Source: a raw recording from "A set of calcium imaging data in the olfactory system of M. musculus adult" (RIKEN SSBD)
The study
In vivo two-photon GCaMP imaging of sensory neurons, their axon terminals in olfactory bulb glomeruli, and mitral/tufted cells, comparing activity during nasal airflow and during odors at several dilutions.

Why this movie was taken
It is one trial of a concentration series that includes guaiacol and acetophenone at 1:300 and 1:8100 and a blank. Here a tracheotomized living mouse receives guaiacol 1:300 (odor and dilution inferred from the file label). GCaMP3, brighter when calcium rises, is imaged in mitral/tufted cells, inferred to be dendrites in glomeruli. Artificial sniffing is inferred at one cycle per 0.6 s. Both panels show the same 453 x 24 µm strip (0.66 µm per pixel, enlarged 3x). Top: fluorescence in gray, lightly smoothed. Bottom: dF/F against the mean of 48-53 s, 4 µm blur: black no change, red +30%, yellow +80%, white +150% or more, blue -25%, cyan -50%. There are 214 frames, 0.103 s apart, each the mean of 3 scans, covering 48.0-69.9 s of a 73 s recording. Stimulus times were not recorded; onset near 55 s is inferred from other sampled trials' signals. Detector offset is not subtracted, and motion and bleaching are not corrected. Glomerular borders are not labelled.

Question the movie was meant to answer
Does mitral/tufted cell calcium change around odor delivery, and if so where, when and in which direction?

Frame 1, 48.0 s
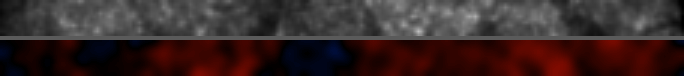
Mitral and tufted cells, the output neurons of the olfactory bulb, are at rest here before the inferred odor onset, with modest calcium fluctuations. Each usually sends one apical dendrite into a single glomerulus, where its tuft receives glutamate from sensory axons that share one odorant receptor. Periglomerular and short-axon cells shape that input, and granule cells inhibit the lateral dendrites deeper down, so an odor can excite some glomerular outputs and suppress others. Sensory neurons can also respond to airflow itself, so artificial sniffing probably keeps the circuit rhythmically active even without odor. Guaiacol will test whether odor adds to, or cuts into, that ongoing activity.

GCaMP3 fills a mottled neuropil broken by darker gaps, consistent with dendritic tufts in several neighbouring glomeruli, since mouse glomeruli typically span 50–100 µm and this strip is 453 µm long. Calcium signal is slightly above its 48–53 s average across much of the strip, roughly 5–10%, while the far-left tuft and the one just beyond the central gap sit at their mean. These neurons are therefore not silent or uniform. The broad elevation could be the tail of a sniff-driven rise or spontaneous activity, though small tissue motion or early bleaching could contribute; one frame cannot separate these.

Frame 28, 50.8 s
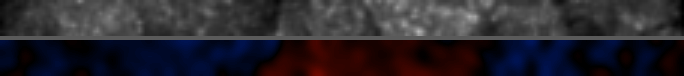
The mitral/tufted tufts are already rhythmically active before the inferred odor onset, and neighbouring tufts do not all keep the same phase. In the brightest central tuft, calcium peaks about 10–15% above its mean at 48.5, 49.1, 49.6 and 50.3 s and falls about as far below in between, one cycle per 0.6 s. The far-left tuft and the one between the gap and the brightest tuft swing nearly in step with it, more weakly, but the tuft left of the dark gap peaks about 0.2 s later and dips while the brightest one is high. At 50.8 s the elevated zone ends close to that gap, as expected if each glomerulus acts as a unit fed by its own receptor type.

The period matches the inferred artificial sniff, so airflow-driven input to sensory neurons probably paces this; in other mice, sensory axons and output neurons lock to sniffing without odor [PMC7378796]. Timing offsets could come from input strength and local inhibition. Regular recovery rules out bleaching as the cause, and the mottled texture stays in place to within a fraction of a micrometre, so motion is unlikely. Guaiacol's effect must exceed or reshape these swings.

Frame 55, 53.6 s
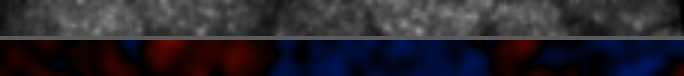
The mitral/tufted tufts are still cycling through baseline activity, and the swings separate along apparent glomerular borders. The tuft just left of the central dark gap repeatedly runs out of phase with the central pair: it rises at 51.7 s while they sit near or below their mean, falls at 52.6 s while they are elevated, and is high again at 53.6 s as they drop. The lag is about 0.2 s, a third of a sniff, and it stays constant from cycle to cycle. The tuft beyond the brightest one reaches its largest peak so far, about 15% at 52.1 s, then falls slightly below its mean by 53.1 s.

Such changes across whole tufts, stopping at dark gaps, argue against detector noise or uniform tissue motion. Sister cells probably rise together through shared receptor input and dendritic coupling. The fixed lag could reflect different airflow-response latencies or inhibition between glomeruli; these data cannot distinguish them.

Averaged over whole sniffs, every tuft stays within about 7% of its mean. No tuft yet holds a sustained change, so this remains the baseline for guaiacol.

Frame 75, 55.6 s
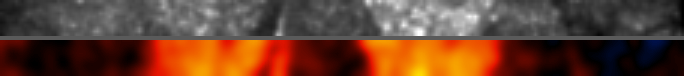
Two sets of mitral/tufted tufts are now strongly excited together, but only one of these responses is clearly due to odor. Near baseline at 55.3 s, the brightest central tuft and the tuft left of the dark gap reach about 55% and 50% above their means by 55.6 s, far beyond the earlier swings of up to about 15%. In the matched blank trial the central tuft also jumps about 40% at this moment, while the left one only keeps cycling. The left tuft is therefore probably receiving guaiacol-sensitive receptor input, which depolarizes its dendrites and drives calcium entry; the central one may partly be responding to a change in airflow or to residual odor when the valve switches. Each active zone spans about 75–80 µm, a typical glomerular width, and a thin process along the gap, perhaps a dendrite, rises about 30%.

The tuft between them rises only about 8%, although it had cycled nearly in step with the brightest one. Shared sniff timing therefore does not predict which glomeruli respond. Elsewhere, changes stay within baseline range, so suppression is not evident. Until this step the tufts kept their 0.6 s cycle, which fits airflow pacing.

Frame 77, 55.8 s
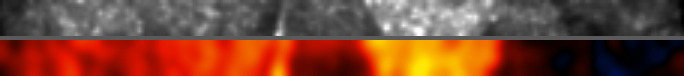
A third group of mitral/tufted tufts joins the response about 0.2 s after the first two, so glomerular outputs are being recruited in sequence, probably within one sniff. The tuft at the far left, spanning roughly 100 µm, is near its mean at 55.6 s, about 10% above it at 55.7 s and roughly 25% by 55.8 s, erasing the sharp step at its neighbour's edge. Its own airflow-driven swings had stayed below 10%, and it makes no such rise in the matched blank trial, so this is probably odor. Its receptor input may be less sensitive to guaiacol and so reach firing threshold later, though delayed release from local inhibition is possible.

The early responders are already diverging: the brightest tuft reaches nearly 70% at 55.7 s and levels off, while the left one eases from 50% to just under 40%. The thin process holds its rise as the left tuft slips, so it may not belong to that tuft. The tuft between stays weak at about 15%, and the far right remains within baseline range.

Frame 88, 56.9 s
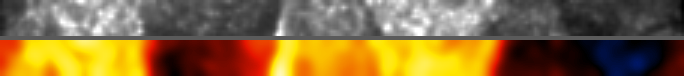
Guaiacol has now split the mitral/tufted outputs into sustained, delayed and fading responders. The far-left tuft slips slightly by 56.0 s, then climbs to roughly 70% by 56.5 s and 80% by 56.9 s. The tuft between the gap and the brightest one, about 15% at 56.0 s, reaches about 50% at 56.4 s and 64% by 56.9 s, so it is a late responder. Neither rises in the matched blank trial. Their steps follow the 0.6 s cycle, so successive odor pulses probably summate in weakly driven glomeruli.

The brightest tuft peaks near 95% at 56.2 s, about twice its rise in the blank, so guaiacol probably adds to whatever valve switching evokes there. The tuft left of the gap does the reverse of its neighbours, sliding from about 43% at 55.9 s to 25% by 56.3 s and 12–13% by 56.9 s, last at its edge near the gap. Lateral inhibition through short-axon, periglomerular or granule cells is plausible; adaptation is an alternative. The process along the gap reaches 80–100%.

At the far right, the sniff-averaged signal settles roughly 8% below its mean, lower than any baseline average and not matched in the blank, hinting at mild suppression.

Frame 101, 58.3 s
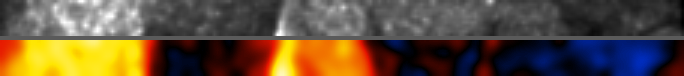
Excitation is now ending in one glomerulus while it persists in others. The brightest tuft, still about 70% above its mean at 57.4 s, drops to about 33% by 57.7 s, pauses, then returns to baseline by 58.3 s. The far-left tuft cycles between about 60 and 85% and the one beside the gap between about 45 and 65%, so odor is probably still arriving and this shutdown is local. Lateral inhibition, reduced transmitter release from sensory axons or receptor adaptation could each silence these mitral/tufted cells; fading GCaMP3 probably trails the drop in spiking.

Odor has also retimed the outputs within the sniff. Before onset the far-left and brightest tufts peaked together; now the far-left one peaks near 57.0, 57.7 and 58.3 s and the fading one at 57.4 and 57.9 s. Against the far-right cells, whose timing holds, the far-left tuft has moved roughly 0.1 s later and the one beside the gap about 0.2 s later. No such shift occurs in the blank trial. Guaiacol input and airflow input probably reach a glomerulus at different sniff phases, so timing as well as strength can carry odor information.

At the far right, calcium still cycles but averages about 10% below its mean, mild suppression that does not clearly extend to the tuft beside the fading one.

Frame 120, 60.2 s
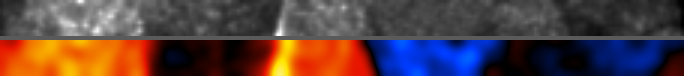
The central glomerulus has now reversed: its mitral/tufted tuft, near baseline at 58.3–58.6 s, falls to about 11% below its mean by 58.9 s and 20% by 59.6 s, then stays there. Baseline dips were brief; this one holds across a glomerulus-wide patch, and the tuft's 0.6 s rhythm, about 10% either side of its mean before odor, shrinks to 1% or less. Excitation has therefore probably given way to loss of the airflow-driven activity included in the baseline mean. In other mouse recordings, suppressed mitral/tufted calcium was nearly always accompanied by reduced glutamate signal in the same glomerulus [PMC8059884], so weakened sensory drive is at least as plausible as delayed inhibition. The same tuft falls in acetophenone trials without being excited first, so prior firing is not always needed.

The tuft beyond it still alternates, high at 59.3 and 59.9 s, so sniffing continues. The far-right cells peak near baseline at those times, and their average dip shrinks to about 5%.

Excitation is nearly maintained at the far left, where the tuft swings between about 55 and 85% and its sniff average slips only from just over 70 to the high 60s. Beside the gap the average declines from about 50 to the low 40s, consistent with slow adaptation.

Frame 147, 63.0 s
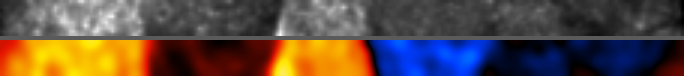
Two excited glomeruli surge briefly at a moment that probably marks the end of odor delivery. Sniff-averaged calcium in the far-left tuft rises from about 65% at 61 s to just over 80% at 62 s, then is back near 67% by 63.0 s; the tuft beside the gap sags to about 35%, rebounds to about 55% with a peak of 71% at 62.4 s, and stays near 50%. Steps at 61.2–61.7 s occur in some tufts in the weaker-guaiacol and acetophenone trials too, with a small one in the blank, so a valve switch, probably odor shutting off, is likelier than renewed sensitivity. GCaMP3 should fade within about a second or two without fresh calcium entry, so lingering odor or persistent dendritic excitation must sustain what follows.

The central tuft meanwhile stays about 22–25% below its mean, with the same sharp edge and almost no rhythm. Such steady loss beside strengthening neighbours argues against bleaching, and suggests tonic inhibition or failed sensory input. The tuft beyond it still swings, from about 8% above its mean at 61.1 s to slightly below afterward. The process along the gap rebounds to about 80% at 61.8 s but stays near 55% through its neighbour's 62.4 s peak, supporting a partly separate source.

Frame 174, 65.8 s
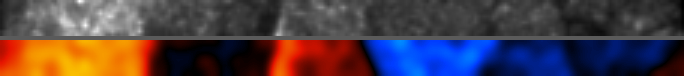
The tuft beside the gap is steadily losing its drive while the far-left one barely weakens. Over successive sniffs its mitral/tufted calcium peaks fall from about 62% at 63.1 s to 53, 45 and then about 40% above its mean, and its troughs from about 30% at 63.4 s to 17% at 65.8 s, so its sniff average roughly halves. The far-left tuft still cycles around 60–65%, near 60% at both of those matched low points.

The step at 61.2–61.7 s seen across trials suggests that odor delivery has already stopped. If so, both outputs outlast it by different amounts. In the weaker guaiacol trial the far-left tuft is back near baseline by about 64.5 s, so its persistence here probably depends on concentration: guaiacol lingering in the nasal mucus, or slow deactivation of strongly driven sensory neurons.

The central tuft remains about 25% below its mean, so its suppression does not yet lift. The process along the gap now rises and falls in step with the tuft beside it and dims alongside it, weakening the separate-source reading. Far-right cells reach baseline at 65.3 s and dip again, still cycling.

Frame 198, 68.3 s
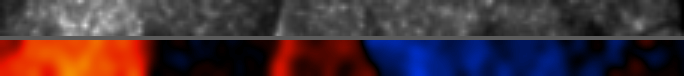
The central tuft begins to escape its long suppression, the first clear lift in over 8 s. Its mitral/tufted calcium stays about 25% below its mean through 68.0 s, then rises to about 18% below at 68.2 s and 12% below at 68.3 s, with the tuft's mottled texture visible again. The low points of the left-hand tufts at 65.8, 67.0 and 68.3 s fall two sniffs apart, yet this tuft rose only at the last, so sniff phase alone does not explain it. Airflow-driven firing is probably resuming, either because local inhibition is lifting or because sensory axons are recovering from desensitization or depletion; one small rise cannot show whether it will last.

At those matched phases the far-left tuft slides from about 60% to just over 40%, and the tuft beside the gap from 17% to just under 10%, though both rebound between. Excitation and suppression are therefore weakening together, as expected if guaiacol is clearing after a delivery that probably ended several seconds earlier, although the valve time was not recorded.

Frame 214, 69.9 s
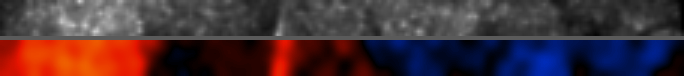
The central tuft has its rhythm back, so the suppression that followed its excitation is reversible. Its mitral/tufted calcium now peaks once per sniff and higher each time, from 12% below its mean at 68.3 s to 4% below at 68.9 s and about 11% above at 69.5 s, when the sharp edge with its neighbour disappears; it ends about 5–10% below, close to its level in the blank trial. Airflow-driven firing has probably resumed as inhibition lifts or sensory axons recover, and this return rules out bleaching as the cause of the loss.

Its timing against the far-right cells is also close to what it was before odor. The far-left tuft and the one beside the gap, once in step with it or slightly ahead, still peak about 0.2 s later, at 69.1 and 69.7 s, so odor's retiming outlasts most of its excitation there.

The tuft left of the gap swings from near its mean to about 18% above, and the one beside the gap averages about 10% above, so both have almost reached baseline. The far-left tuft still holds about 40–50%, too long for GCaMP3 decay after a brief pulse, so residual odor or persistent firing probably sustains it. The tuft beyond the central one averages about 12% low, roughly twice its dip in the blank, so slow drift may account for part of this.

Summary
Mitral and tufted cells carry each glomerulus's output, combining receptor-specific sensory input with local inhibition. From 48 to 55 s their tufts cycle once per 0.6 s, matching the inferred sniff, by up to about 15%; most peak together, but the tuft left of the dark gap lags by about 0.2 s. At 55.6 s that tuft and the brightest central tuft jump to 50–55% above their means. The left one fades to about 12% by 56.9 s, while the far-left tuft and the one just beyond the gap build over the next sniffs, to about 80% and 64%.

The central tuft peaks near 95% at 56.2 s, falls to baseline by 58.3 s and sits 20–27% below it, almost without rhythm, from about 59.6 to 68.0 s. Its rhythm then returns, peaking about 11% above its mean at 69.5 s. The tuft beside the gap nearly reaches baseline by 69.9 s; the far-left one still holds about 40–50%. Local inhibition or changed sensory input could explain the reversal.

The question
Yes: calcium changes in both directions, by glomerulus-sized region. Excitation is brief left of the gap and in the central tuft (55.6 s), and prolonged at the far left and beside the gap (58.3, 63.0 s). Suppression is clearest in the central tuft after its excitation (63.0 s), and largely recovers by 69.4–69.9 s. The far right averages about 10% below its mean around 57–58.5 s, a mild and less certain suppression.

The movie answers where, when and in which direction clearly, but attribution to guaiacol only partly. In the matched blank trial the left and far-left tufts and the one beside the gap do not respond, so those responses are probably odor. The central tuft does jump by 40–50% in the blank and then decays, to about 10% below its mean, keeping its rhythm. Guaiacol roughly doubles its peak and adds the deep, silent suppression, but its onset is not purely odor. Steps at 61.2–61.7 s across trials suggest that delivery ended then; valve times were not recorded, and there is one trial per condition. Without offset subtraction, true fractional changes may be larger.

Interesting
1. One glomerulus switches from strong excitation to long suppression while its neighbours stay excited. The reversal is very likely real; its cause is unknown. In other mice, suppressed mitral/tufted calcium was nearly always accompanied by reduced glutamate signal [PMC8059884], and here acetophenone suppresses the same tuft without exciting it first, so loss of sensory drive deserves equal weight with lateral inhibition. Imaging sensory axon terminals in the same glomerulus, then blocking GABA receptors locally, would separate these.

2. Odor retimes outputs as well as driving them. The far-left tuft comes to peak about 0.1 s later in the sniff and the one beside the gap about 0.2 s later, while the far-right cells hold their timing. The shift recurs at the weaker dilution and is absent in the blank, so confidence is fairly high that it is odor-related. Recording sniff and valve times and repeating trials would show whether phase identifies the odor.

3. Responses persist differently after delivery probably ends. The far-left tuft stays excited for about 8 s here but returns to baseline within about 3 s at the weaker dilution. Lingering odor, slow sensory deactivation or persistent dendritic firing are possible. Confidence is moderate, from one trial each; measuring odor in the nose and imaging sensory axons would test it.

